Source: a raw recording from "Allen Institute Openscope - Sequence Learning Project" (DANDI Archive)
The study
Head-fixed mice on a running wheel passively watch three 2 s greyscale natural movie clips (A, B, C) while two-photon microscopy images four visual cortical areas at two depths each. Random-order sessions come before and after training on the repeated sequence A-B-C. The study asks whether cortical neurons come to predict a learned sequence, and whether this is common to several areas.

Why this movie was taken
It is one of many recordings, not chosen for what it shows, and may be uneventful. Awake male mouse 684475 (Cux2-CreERT2;Camk2a-tTA;Ai93(TITL-GCaMP6f)), 108 days old, three earlier training sessions, 49 min into a random-order session; lateromedial visual cortex (LM), 165 µm deep. GCaMP6f in upper-layer excitatory neurons brightens when a cell fires. Left: fluorescence. Right: dF/F against each pixel's median in this clip, 0% black to +27% white, more smoothed, dim pixels damped; flickering speckle is noise. 142 frames over 59.26 s, 4 raw frames averaged in each; pixels 1.2 µm; motion-corrected by the authors, bleaching uncorrected. Running speed 0 throughout. Onsets (s): A 14.8, 22.8, 28.8, 32.8, 34.8; B 2.8, 4.8, 18.8, 24.8, 36.8, 40.8, 46.8, 50.8; C -1.2, 0.8, 8.8, 16.8, 30.8, 38.8, 48.8; grey 6.8, 10.8, 12.8, 20.8, 26.8, 42.8, 44.8, 52.8, 54.8, 56.8, 58.8.

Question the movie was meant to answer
Does fluorescence in this field change during the clip, where and when, and does any change relate to the clips or grey screen?

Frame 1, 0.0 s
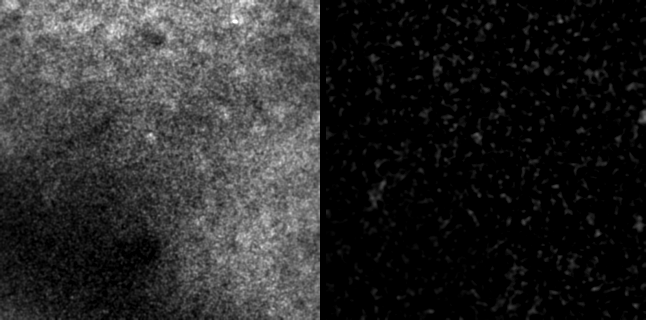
Excitatory pyramidal neurons of layer 2/3 in LM, a higher visual area that receives much of its drive from V1, are being filmed with their surrounding mesh of dendrites and axons. When such a cell fires, voltage-gated channels admit calcium, which binds GCaMP6f and brightens it. The signal rises within about a tenth of a second and fades over several tenths or more, so each averaged frame blurs individual spikes. In other work, layer 2/3 visual neurons respond sparsely and selectively to natural movies. Here the clips come in random order, so the recording can test responses to each clip or to grey, but not a fixed A-B-C order within this minute.

The mouse is stationary and clip C has been on for about 1.2 s. The population looks quiet: fluorescence is mostly diffuse neuropil, with a few small bright spots that could be somata or processes, and few cell bodies are resolved. The dF/F map holds mainly weak speckle, with slightly stronger patches at one edge of the field and inside the large dim region, which one frame cannot separate from noise. The dim region probably lies beneath a surface vessel that absorbs light, so darkness there does not show that its neurons are silent.

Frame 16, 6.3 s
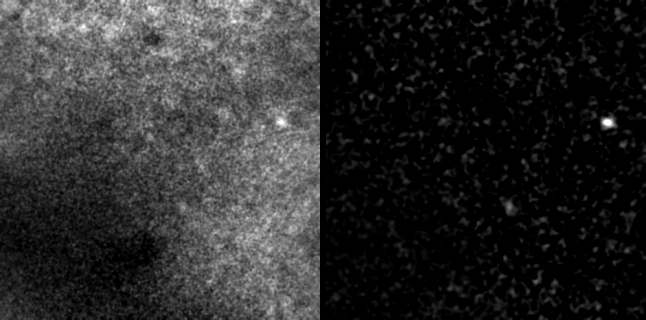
Single pyramidal neurons are firing sparsely, and two of them do so at matching moments of repeated clips. In the dim region, a soma-sized cell brightens at 0.4 s, 1.6 s into C, is silent at 0.8 s, and lights again at 2.1 and 2.5 s, 1.3 and 1.7 s into the next C. The weak patch there at 0.0 s was probably the start of its first response, so neurons under the presumed vessel can still be detected. Near one edge of the field, a compact soma-sized cell brightens at 4.2 s, is back to baseline at 5.0 s, and is brighter still at 6.3 s, 1.4 and 1.5 s into two consecutive showings of B. Each cell may be driven by a late feature of its clip, though two showings cannot exclude chance.

Other sources rise only once, among them a cell higher in the field that is strong at 0.4 s and a weak one just outside the dim region at 3.4 s, 0.6 s into B.

Weak diffuse dF/F rises at 3.4 s and, slightly less, at 5.9 s, partway through each B, and is gone again by 4.6 and 6.3 s. This may be shared neuropil activity or a slight focus shift.

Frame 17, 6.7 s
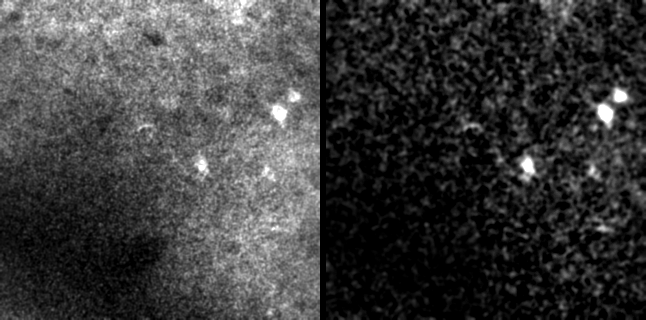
Several neurons switch on almost together as clip B ends. Within about 0.4 s, two adjacent soma-sized sources near the edge of the field and a third nearer the center pass the top of the dF/F scale, while a fainter source and a thin curved structure, perhaps a cell rim or process, also appear. Such a rapid rise suits GCaMP6f reporting spike-driven calcium entry. The larger edge source is centered about 11 µm from the one seen at 6.3 s and partly overlaps its site, so it is probably a neighbor, though a different section through the same cell is possible.

These cells may share late-B drive. Any offset response depends on whether this averaged frame extends past grey onset at 6.8 s.

Weak dF/F also rises across the field outside the dim region, to about 2% above its median, well beyond the small rise at 5.9 s. Shared neuropil input could accompany the burst. A focus shift could contribute despite zero running, but several background spots stay in place, making sideways movement an unlikely cause.

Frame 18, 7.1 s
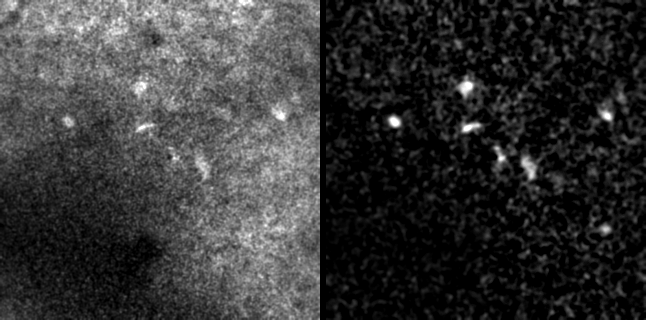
Activity passes from one small group of neurons to another as B gives way to grey. Two soma-sized sources that were quiet at 6.7 s now brighten, one just outside the dim region, where a cell lit weakly at 3.4 s, and one higher in the field, along with a short forked source, probably a process. The curved structure also strengthens. Meanwhile the smaller edge cell falls nearly to baseline, its larger neighbor shrinks and the central source dims, consistent with GCaMP6f releasing calcium after a brief burst.

This frame falls essentially after grey onset at 6.8 s, so the newcomers may be responding to the loss of the movie or to grey itself. The cell outside the dim region also fired 0.6 s after C changed to B, so for it the change on the screen may matter more than grey. Calcium from spikes at the very end of B remains possible.

Diffuse dF/F has fallen to about half its peak but is still raised. The surviving sources also change outline, and the curved one looks straighter, so a small focus shift could contribute to which cells appear.

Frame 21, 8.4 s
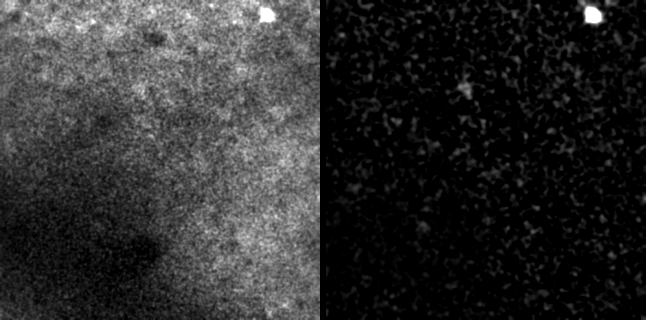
One neuron fires strongly in the middle of the grey period while the ensemble around the end of B falls silent. Near the margin of the field, a soma-sized cell goes from baseline at 7.6 s to beyond the top of the dF/F scale at 8.0 s and is still there at 8.4 s. This suggests a burst or continued spiking, although clipping hides its peak. It starts about 0.8 to 1.2 s after grey onset and before C at 8.8 s, so nothing on the screen has just changed. Spontaneous, internally driven firing is a likely explanation, but later grey periods could reveal a delayed response to grey.

The two cells that appeared at 7.1 s fade stepwise; only the one higher in the field is still faintly visible at 8.4 s, as expected when calcium is cleared after a burst. The curved and forked structures instead almost vanish by 7.6 s. Brief calcium in thin processes could do this. A focus shift is the less likely reason, because the static background looks the same before and after they disappear.

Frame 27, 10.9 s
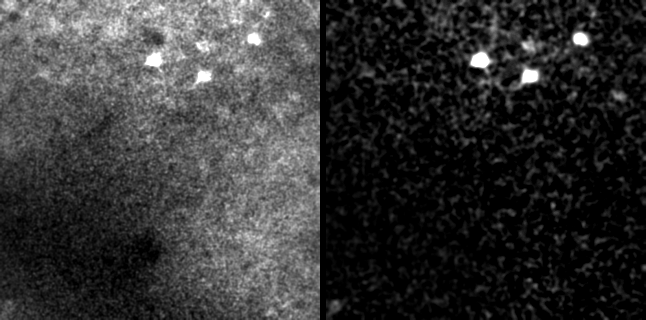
Three soma-sized pyramidal neurons switch on together as clip C gives way to grey, after little strong firing during C itself. All three exceed the top of the dF/F scale at 10.9 s, with a fainter source between them. One has a short tail, probably a proximal dendrite filling with calcium. That cell was weakly active at 10.1 s, 1.3 s into C, and faded by 10.5 s, so C may have partly driven it. At 10.5 s two weak signals recall the C showing at 0.4 s: a small source higher in the field and a faint rise in the dim-region cell, each at its earlier site and again about 1.6 to 1.7 s into C.

This is the second clip-to-grey transition with a multi-cell burst, and as at 6.7 s, diffuse dF/F rises too, here mostly around the active cells. Shared neuropil input is therefore plausible. The averaged frame lies around grey onset at 10.8 s, so it cannot separate an offset response from late-C drive or a spontaneous population event.

The cell that burst during the earlier grey stays bright past C onset, shrinks by 9.2 s and is nearly at baseline by 9.7 s. C's arrival evidently did not sustain its firing.

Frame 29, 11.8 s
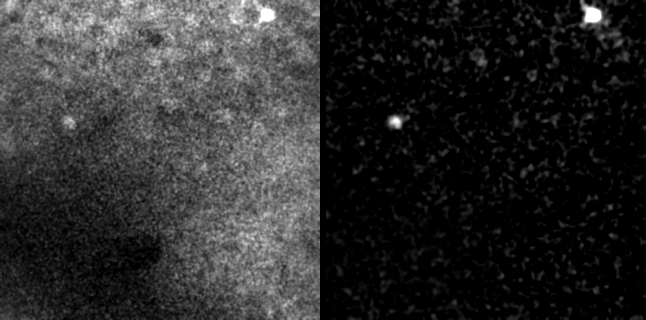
The ensemble at the end of C falls silent, and two other neurons take over during grey, the same two and in the same order as in the previous grey. Of the three burst cells, only the largest stays strongly active at 11.3 s, while the other two are already faint. By 11.8 s all are near baseline, as expected if a short burst ends and calcium is cleared.

The cell just outside the dim region brightens by 11.3 s, 0.5 s after grey onset, and persists at 11.8 s, when the margin cell exceeds the dF/F scale, 1.0 s after onset. After the change to grey at 6.8 s, these two sites, matching within about 2 µm, lit 0.3 and 1.2 s after onset. The repeat makes a response to losing the clip, or to grey itself, more plausible, with the second cell delayed or recruited through the local circuit. Two spontaneous events could still coincide by chance.

Diffuse dF/F subsides again, so that rise was brief too.

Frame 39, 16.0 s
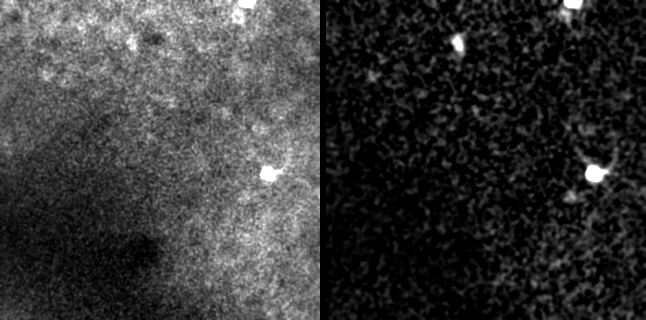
Clip A now recruits, or at least coincides with, firing in a succession of neurons after grey had left the population nearly silent. A weak source at the field edge is active at 15.1 s, 0.3 s into A, and a soma-sized cell on the opposite side lights up at 15.6 s, 0.8 s in. At 16.0 s, 1.2 s in, three others exceed the dF/F scale that were silent at both earlier moments. The staggered order favors drive by successive content in A over one shared onset response, but it is the first A here, so chance coincidence remains possible.

The brightest cell shows thin branches leaving its soma, probably proximal dendrites filled with calcium as spikes propagate back into them. Weak dF/F across the field is also higher, so shared neuropil input may accompany the firing.

During the preceding grey, the margin cell fades by 13.0 s. One of the three cells from 10.9 s fires again near it at 12.6 s, and a short process, probably a stretch of dendrite or axon, lights briefly. A diffuse source peaks near 13.9 s, and by 14.7 s almost nothing is active. Grey thus evokes no sustained firing in the cells seen here.

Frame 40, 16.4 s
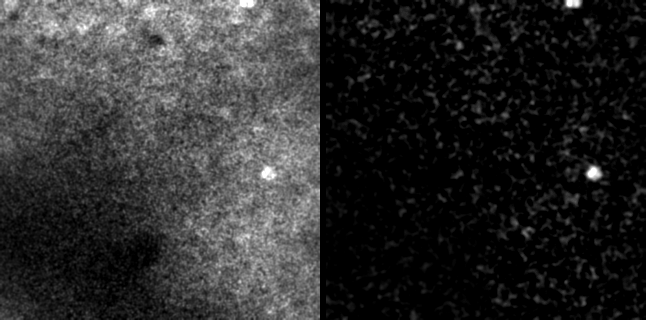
The burst during A is already ending while the clip is still on, so these neurons appear to have fired briefly rather than throughout A. At 16.4 s, about 1.6 s into the clip, the brightest cell and the one at the field edge still exceed the dF/F scale over a smaller core, while the third is nearly at baseline. GCaMP6f is probably reporting calcium clearance after spiking stops or slows, with the third cell perhaps having fired fewer spikes.

The brightest cell's dendrites fade almost completely before its soma does. Thin processes have more membrane relative to their volume, so pumps can clear their calcium faster, although a small focus shift could also hide them. Diffuse dF/F falls too, consistent with a short shared input. C does not begin until 16.8 s, so its arrival cannot explain this decline. A brief feature of A or a spontaneous event remains possible; the next A, at 22.8 s, offers a test.

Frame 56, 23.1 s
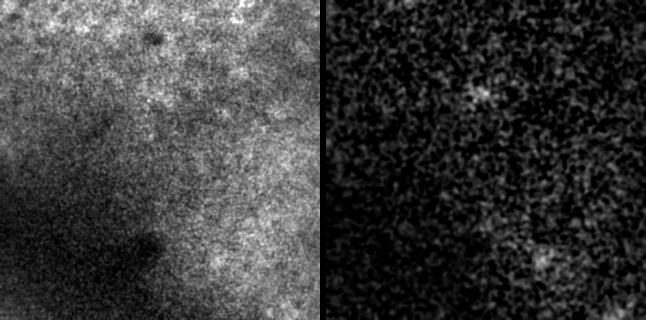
The population drops back to sparse firing, with single neurons active late in C and late in B, before weak, broad activity appears early in the second A. The A-burst cells have faded by 17.7 s. During C, a small source near the field margin is active at 17.2 and 17.7 s. The dim-region cell lights at 18.1 and 18.5 s, 1.3 and 1.7 s into C, the same site and timing as at 2.1 and 2.5 s. It has now risen late in every C seen, though only weakly in the one at 8.8 s.

B raises diffuse dF/F at 19.8 s, and at 20.2 s, 1.4 s in, a soma-sized cell higher in the field fires strongly where a weak source lit during the first B. A neighbor joins weakly at 20.6 s. At 21.0 s, 0.2 s into grey, no somata stand out, unlike after the previous B, so a reliable B-offset response looks less likely.

At 23.1 s, 0.3 s into A, two blurred patches and the surrounding neuropil brighten, and the field-edge source of 15.1 s returns faintly. One patch has thin radiating arms at 22.7 s, around A's onset, and occupies the site of the diffuse source at 13.9 s, so it is probably a local tuft of dendrites or an out-of-focus cell. The earlier burst cells fired later in A, so their test is still to come.

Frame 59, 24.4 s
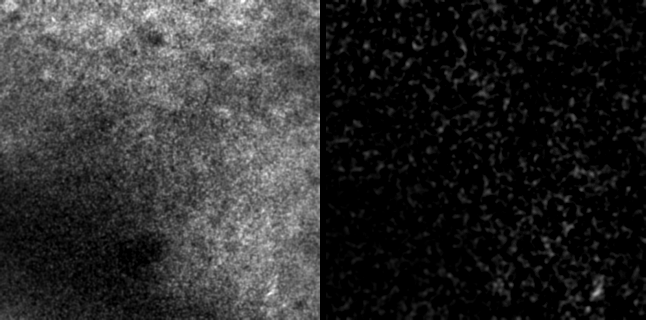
The second A brings back only part of the first A's activity, so if A drives these neurons it does so variably. At 23.5 s, 0.7 s into the clip, the soma-sized cell that lit 0.8 s into the first A fires again at the same site and is faint by 24.0 s. At 24.0 s, 1.2 s in, the brightest cell of the earlier burst shows only a small, elongated signal at its site, and the other two are silent. Such variability is usual: in mouse V1, layer 2/3 neurons answer a repeated movie with brief episodes that keep their timing while their strength changes between trials and weeks [PMC8397750].

Several other short, thin segments also light up at 24.0 s. They are probably stretches of dendrite or axon; their differing orientations argue against sideways motion. Only one, near the field edge, persists to 24.4 s, when the field is otherwise nearly silent.

Diffuse dF/F stays raised through 24.0 s and then drops, and the two early patches subside, consistent with a short shared input. The background stays as sharp as usual, so a focus shift need not be involved.

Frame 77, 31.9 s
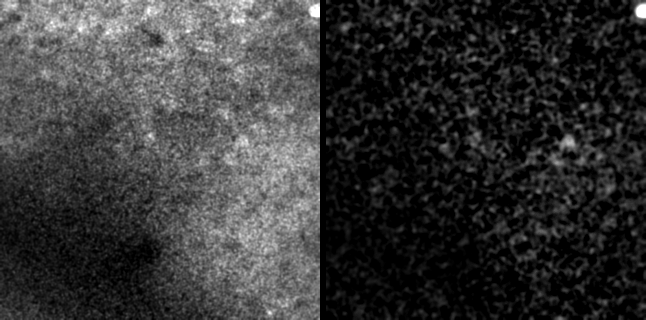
The third A brings back most of the first A's ensemble in the same order, the strongest sign so far that A drives these neurons. The field-edge source lights at 29.0 s, 0.2 s into A; the cell on the opposite side at 29.4 s, 0.6 s in; the brightest cell of the first A and the one higher in the field at 29.8 s, 1.0 s in; and a neighbor of the brightest cell, only weak in the first A, at 30.3 s. The sites match those of the first A within about 2 µm, and the field is silent by 30.7 s.

During the preceding B, the cell just outside the dim region fires at 25.2 s, 0.4 s in, and an upper cell at 26.5 s, 1.7 s in, where a weak source lit late in the previous B. Almost nothing is active at 26.9 s, so the burst around the first B-to-grey change is not a reliable response, and grey stays quiet apart from a faint return of the first cell.

At 31.9 s, 1.1 s into C, a cell cut off by the field corner exceeds the dF/F scale, while a fainter patch and the surrounding neuropil brighten. No comparable event was seen there in earlier Cs, so spontaneous firing or variable drive by C both fit.

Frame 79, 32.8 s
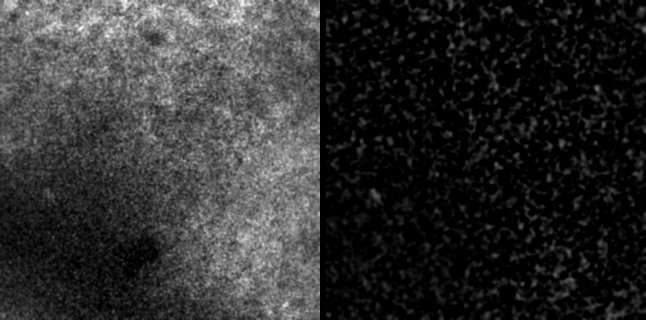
A neuron in the dim region fires late in clip C again, making drive by C likely. At 31.9 s its site is at baseline; at 32.4 s, about 1.6 s into C, a compact soma-sized source stands out in both fluorescence and dF/F. A rise at this site, matching within about 3 µm, came 1.2 to 1.7 s into all four earlier Cs, though only weakly in the C at 8.8 s, and no similar rise has come during A, B or grey. A late feature of C therefore probably excites this one cell, with variable strength. The next C, at 38.8 s, offers a test.

By 32.8 s only a faint remnant persists, suggesting a brief burst followed by calcium clearance. The corner cell also dims by 32.4 s and is nearly at baseline by 32.8 s, while the central patch and diffuse neuropil rise have already subsided by 32.4 s. The fourth A is only just starting, so this quiet field says little about the response to A.

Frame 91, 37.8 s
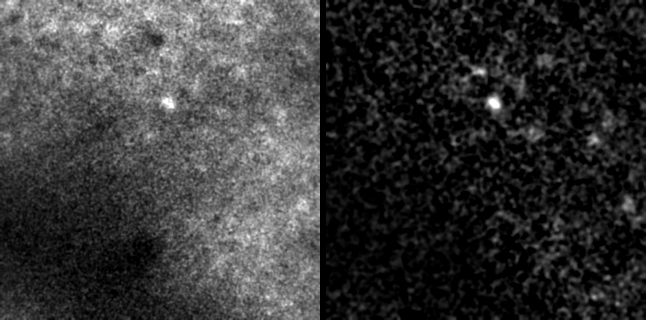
Two consecutive showings of A drive the same ensemble again, with nearly the order seen in the first and third As. The cell on the side opposite the edge fires at 33.6 and 35.7 s, 0.8 and 0.9 s into A. The edge cell, the brightest of the first A, is active 0.8 to 1.7 s into the first of these As, is near baseline 0.5 s into the second, and is strong again from 0.9 s. The upper cell peaks 0.9 to 1.3 s in, and the edge cell's neighbor at 34.0 and 36.1 s, 1.2 and 1.3 s in. Coincidence is now unlikely; successive content of A probably drives them in turn, while the weak second A at 24.0 s shows that the drive varies. At 34.9 s the edge cell fades to a ring whose dark center probably marks its nucleus, which excludes most GCaMP6f.

As B begins, the edge cell fades while two others light up at 37.0 s: the cell just outside the dim region, and one beside the vessel shadow where a weak source lit 0.1 s into an earlier B. B's onset may drive them, though spikes from late A are possible. By 37.8 s they too are silent and another cell fires. Diffuse dF/F rises 1.0 s into B, as at 19.8 s, suggesting shared input, though a focus shift remains possible.

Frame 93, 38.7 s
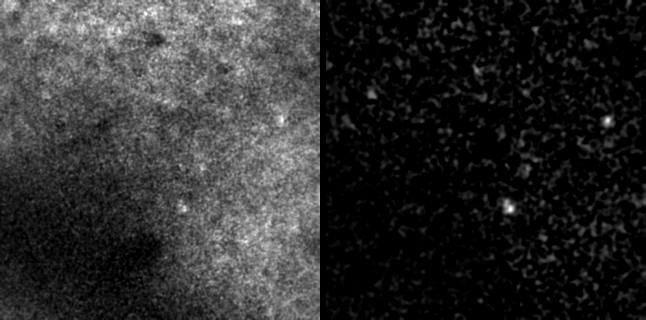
Activity moves to a new set of neurons about 1.4 s into B. As the cell that was strong at 37.8 s fades to a faint remnant, three soma-sized sources pass the top of the dF/F scale at 38.2 s: one higher in the field, already faintly active at 37.8 s, one toward the field edge and one beside the presumed vessel shadow. The first has a slightly dark center, probably its nucleus. The upper cell is almost at baseline by 38.7 s, while the other two are dimmer but stay in place, consistent with brief bursts followed by calcium clearance.

The edge source lies at the site of the late-B cell of 4.2 and 6.3 s, and the upper one at the site that fired late in the two Bs before this one (20.6, 26.5 s), each within about 2 µm. Each neuron has thus fired late in three Bs, which supports late-B drive, although each also missed two. Neither a clip offset nor C's onset at 38.8 s can explain these bursts. Diffuse dF/F is still raised at 38.2 s and near its median by 38.7 s, but at under 2% it is far too weak to account for the cells.

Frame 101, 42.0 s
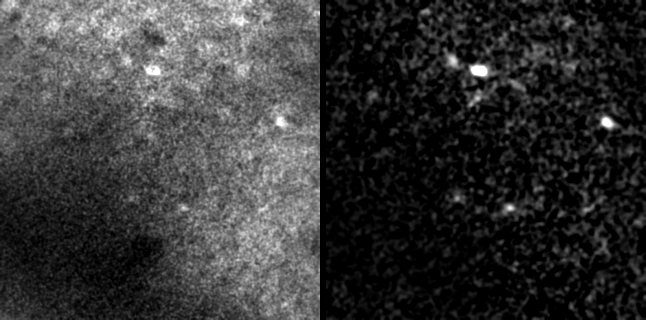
B reactivates the same small set of neurons on two successive showings, adding to the case for clip-related firing. At 42.0 s, 1.2 s into B, sources light up at the same sites as at 38.2 s, 1.4 s into the previous B: the edge cell and upper cell exceed the dF/F scale, while the one beside the vessel shadow is weaker. All were at baseline at 39.1 s, so this is renewed firing, not lingering calcium. The edge cell leads, already active at 41.6 s; it has now fired in four of six Bs, and the upper cell in the last four. Two short segments near the upper soma are probably dendrites filling with calcium. Earlier still, at 41.2 s, 0.4 s into B, the cell that lit 0.2 s into the previous B is strong again, so different neurons mark early and late B.

The awaited C test also supports drive: the dim-region cell fires at its usual site at 40.3 s, 1.5 s into C, and is fading at 40.8 s. Two other neurons peak at 40.8 s; the lower was already weakly active at 40.3 s, so B's onset cannot have started its response.

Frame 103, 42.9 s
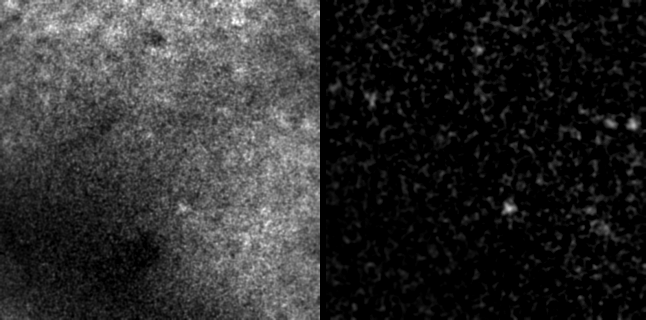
Late B carries the firing through several neurons in turn, and the ensemble then falls nearly silent as grey arrives. At 42.4 s, 1.6 s into B, the upper cell is already fading and its dendritic segments have largely gone. The edge cell stays bright, while the cell beside the vessel shadow strengthens past the top of the dF/F scale. The upper cell also faded before these two in the previous B, so both the membership and the order of decline repeat, adding to the case for drive by late-B content. Two further soma-sized cells, on opposite sides of the field, also light up; the one far from the edge cell was weakly active at the same moment of the previous B.

By 42.9 s the vessel-side cell is the clearest remnant, the edge cell and a source just beside it are weak, and the rest are near baseline. Brief bursts followed by calcium clearance explain this, though a focus shift could sharpen so shared a drop. No strong new group appears around this B-to-grey change, which further weakens a reliable offset response.

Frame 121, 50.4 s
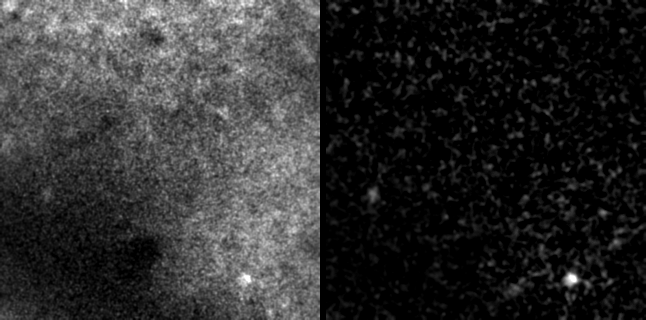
Two consecutive grey screens leave the population almost silent; clips B and C then each bring back neurons seen in earlier showings. No soma stands out at 44.1, 45.4 or 46.7 s, so nothing seen here supports a delayed response to grey.

The late-B set returns in part. One cell is active from 47.5 s, 0.7 s into B, at a site that joined at 42.4 s. The edge cell fires at 47.9 s, 1.1 s in, and at 48.3 s the vessel-side cell and the cell on the opposite side join them; only the upper cell stays quiet. At 48.8 s, as B gives way to C, a cell near the edge exceeds the dF/F scale at the site of the smaller edge cell that burst as B ended at 6.7 s. Late B thus recalls overlapping rather than identical groups. Diffuse dF/F rises about 1 s into B again, as at 19.8 and 37.8 s.

At 50.4 s, 1.6 s into C, the dim-region cell lights up at its usual site, so it has risen late in all seven Cs. Another soma-sized cell, on the far side of the vessel shadow, exceeds the dF/F scale where the lower cell fired late in the previous C. B starts only at 50.8 s, so its onset cannot explain either cell.

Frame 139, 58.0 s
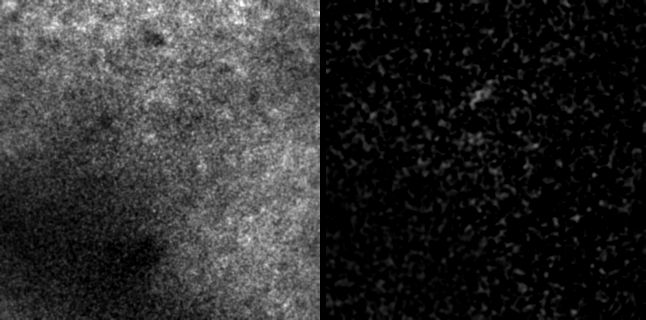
The pyramidal population falls back to near silence as B gives way to a run of grey screens, interrupted by one neuron's burst. The two cells active late in C are at baseline by 51.7 s. At 52.1 s, 1.3 s into B, the edge cell fires weakly, its sixth response in eight Bs, and the vessel-side cell shows only a trace, with no clear diffuse rise. The late-B group is therefore recruited more weakly this time, and nothing of it remains at 53.0 s, 0.2 s into grey.

At 54.2 s, 1.4 s into grey, a soma-sized source near the field center exceeds the dF/F scale, stays bright at 54.6 s, and is gone by 55.5 s. With no recent screen change before it and no matching burst at 56.7 or 58.0 s, spontaneous firing is likely. A weak signal at 57.6 s falls on one of the three sites from 10.9 s, and a faint patch appears higher up at 58.0 s. Overall, activity is sparser during prolonged grey, as expected if clip content supplies much of the drive.

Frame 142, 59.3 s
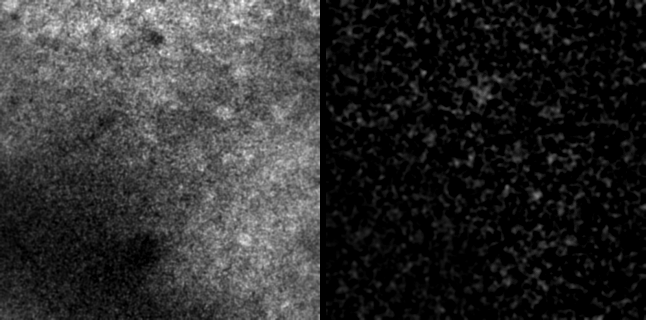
One neuron, or a local cluster of its processes, shows a small, brief calcium rise during otherwise quiet grey. The weak patch at 58.0 s was the start of this event rather than noise: at 58.4 s it sharpens into a compact core with a faint arm, perhaps a dendrite, while staying below the top of the dF/F scale. It shrinks by 58.8 s and is only a diffuse trace at 59.3 s, as expected if a few spikes are followed by calcium clearance. The same spot lit diffusely at 13.9 s in grey and around 22.7 s as A began, so a partly out-of-focus cell that fires now and then is likely.

The rise starts at least 1.2 s into one grey screen and is fading as the next begins, so no change on the screen explains it. It lies higher in the field than the 54.2 s burst, which fits scattered spontaneous firing better than a shared delayed response to grey. Diffuse dF/F stays low, so there is no sign of a field-wide input.

Across the minute, neurons fire in brief, sparse bursts. Matching sites and moments recur in the As, in six of eight Bs and in all seven Cs, so clip content drives part of this activity, with a strength that varies between showings.

